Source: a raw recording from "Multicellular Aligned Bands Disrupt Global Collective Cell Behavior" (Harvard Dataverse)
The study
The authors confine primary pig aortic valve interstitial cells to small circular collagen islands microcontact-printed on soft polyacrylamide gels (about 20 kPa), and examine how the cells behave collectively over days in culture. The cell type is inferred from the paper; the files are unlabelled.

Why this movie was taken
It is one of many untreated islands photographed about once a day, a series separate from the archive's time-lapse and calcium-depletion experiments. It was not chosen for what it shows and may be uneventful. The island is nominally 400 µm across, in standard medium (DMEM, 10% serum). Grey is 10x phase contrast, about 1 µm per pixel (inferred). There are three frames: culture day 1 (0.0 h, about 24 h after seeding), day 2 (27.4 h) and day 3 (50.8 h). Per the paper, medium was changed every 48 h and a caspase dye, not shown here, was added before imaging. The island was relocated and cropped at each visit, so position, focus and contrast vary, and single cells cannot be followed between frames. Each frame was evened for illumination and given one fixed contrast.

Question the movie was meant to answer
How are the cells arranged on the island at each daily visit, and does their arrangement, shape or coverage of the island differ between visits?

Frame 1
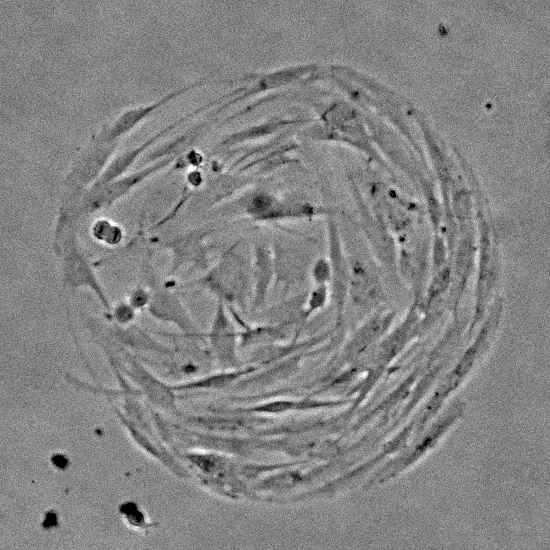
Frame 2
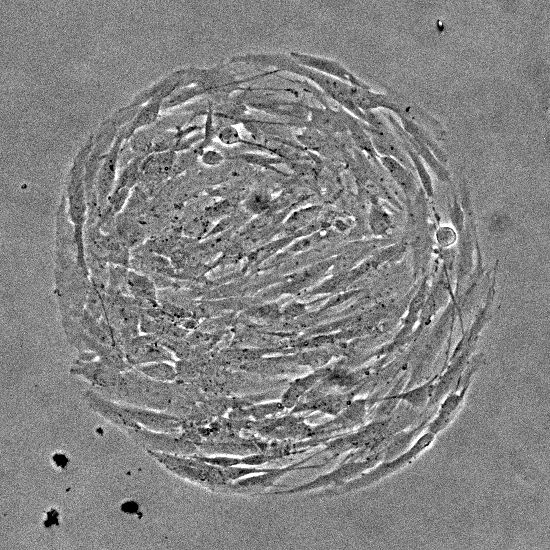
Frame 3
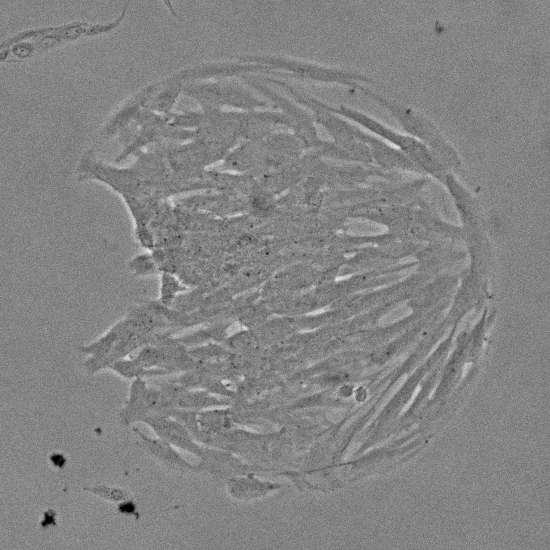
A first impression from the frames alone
Core cells fan into one right-hand site on both days, and the site appears to shift outward, as a half-integer orientation defect moving to the edge would. Seen: day 1 looks mostly concentric. On day 2 the parallel core cells meet the right band abruptly, with curved cells capping their ends. On day 3 the core cells converge on nearly the same height but reach closer to the margin. Established: aligned spindle cells in a circle must carry defects with a total charge of +1, often as two +1/2 defects. Inference: a concentric +1 pattern split, and one +1/2 defect persisted and drifted outward while the opposite pole opened into the bay. Three daily views cannot show the path.

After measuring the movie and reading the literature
Where cell alignments meet lies nearer edge later
On a small round patch of heart-valve cells, the spot where the parallel cells of the middle meet the ring of cells at the edge lay about 60 µm further out on day 3 than on day 2, and in all four patches examined such spots lay, on average, further out each day from day 1 to day 3.

Spindle-shaped cells on a round adhesive island tend to lie along its rim. That constraint forces places where alignment cannot be smooth, often two half-integer (+1/2) defects. The first reader saw one such place at the right of this island and thought it moved outward between days 2 and 3.

What could not be tested comes first. Cells cannot be followed between daily stills, so neither continuity of the defect nor the cause of the shift is shown. The proposed origin, a concentric pattern that split, is not supported: on day 1 the right side has no net charge in 112/150 runs and the core gives no stable defect.

The rest holds. Debris registers the visits to 1-4 px. A single +1/2 lies at 0.58 of the radius on day 2 and 0.82 on day 3. Charge was present in 150/150 and 147/150 bootstrap runs, and the ranges of radius do not overlap. A two-defect model gives 0.49 and 0.84, and the latter does not depend on how the open bay is masked.

Mean fitted radius rises each day in 4 of 4 islands. From day 1 to 2, 7 of 8 poles go outward; from day 2 to 3, all 5 that stayed closed do. The day 3 step is weaker by direct detection: two poles in other islands go slightly inward at fine scale, some are no longer resolved, and in 29-2 the day 2 positions fit day 3 almost as well. On day 3 rim-parallel order is lower at the poles than at the equator in all four islands, though only slightly at this island's right pole. This fits a central band reaching the rim, or rim cells lost there; the images do not separate the two. A sideways slide after the left side opened may contribute here.

Three large openings, in two islands, lie within about 12° of former poles (P = 0.012, post hoc). Five of eight poles did not open by day 3, so this is a lead and not a forecast rule.

The source paper could not be opened. Its title concerns aligned bands; from memory, its abstract reports high traction and detachment at band ends. The nearest work I opened describes two +1/2 defects in discs at rest at 0.669. Day 3 fits lie beyond that in 4 of 4 islands, which I did not find in print after a limited search. I rate this a real observation and a new case of a known kind. Time-lapse from day 1 to 3, with defects tracked, would settle continuity and order of events.

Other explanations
1. Sheet slide: after the left side opened, the core slid right. For: bay and largest shift fall on the same day; cannot be excluded here. Against as a general cause: outward trend by day 2 in the three other islands, before any large opening (day 2 of 29-2 measured; 1-1 and 19-2 by eye). About 20% as main cause in this island.
2. Band erosion: rim cells at the pole die, detach or turn. For: right band thins; rounded cell in it on day 2; pole rim order falls. Against: nothing decisive. Compatible with the best reading; about 30% as contributor.
3. Settling to passive equilibrium, r/R 0.669. For: in 1-1 day 2, 0.669 fits as well as the free fit (0.841 against 0.842), and in this island on day 3 only slightly worse (0.832 against 0.859). Against: day 3 fit is worse at 0.669 in 4 of 4 islands, clearly in 1-1 and 19-2 (0.765 against 0.846; 0.779 against 0.893). About 10%.
4. Artefact (registration, focus, circle). Below 3% for the right-hand shift.
5. A re-formed defect without shared identity: cannot be excluded.

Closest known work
Nearest opened: PMC8767198, which reviews Duclos et al.: spindle cells in a disc hold only two +1/2 defects, at equilibrium r/R = 5^(-1/4), about 0.669. Same: two +1/2 defects, tangential rim. Left as new: fitted radii rising daily and lying beyond 0.669 on day 3 (4 of 4 islands), with rim order lost at the poles, in valve interstitial cells.
Duclos et al. 2016, Nat Phys: not opened; known here only through PMC8767198.
PMC5789434 (opened): theory; half-charge defects gather near the boundary and leave a uniform core. Passive, no cells or time course.
PMC13469578 (opened): model of holes tied to +1/2 defects, citing MDCK experiments. Differs in cell type, geometry and mechanism.
PMC10019763 (opened): moving or stationary +1/2 defects in myoblast sheets lead to bilayers; no boundary, no rupture.
PMC10334361 (source): not readable.

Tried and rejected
Measurements against the reading. Day 1 in this island gives no stable core defect and its left pole fits inward from day 1 to 2. Direct detection does not show the day 3 outward step at every pole: in 1-1 the left one appears at the rim (0.92) only at 14 px, and an extra +1/2, -1/2 pair lies inside; in 19-2 the left one goes 0.92 to 0.84 at 14 px and the right vanishes; in 29-2 the lower one goes 0.92 to 0.83 at 14 px, beside an opening. Fitted values of 1.0 mean 'at or beyond the rim, no longer resolved'; there the field is close to uniform. In 29-2 day 3 the previous day's positions fit almost equally well (0.884 against 0.888), so that step is not established. The fit assumes a tangential rim, which fails at the poles on day 3.
Could it be produced by processing? Smoothing pulls defects away from the rim (day 2: 0.59 at 14 px, 0.55 at 28 px), opposite to the trend. Charge in the empty bay is background and was discarded. Relocation and cropping are covered by debris (this island) and circle jitter (all). Three daily stills hide the path.
Left out: 1-1 day 4 (poor focus), 29-2 day 4 (detached). 19-2 day 4 was fitted and stays at 1.0. The empty-area detector missed small rim gaps in 19-2 day 4.

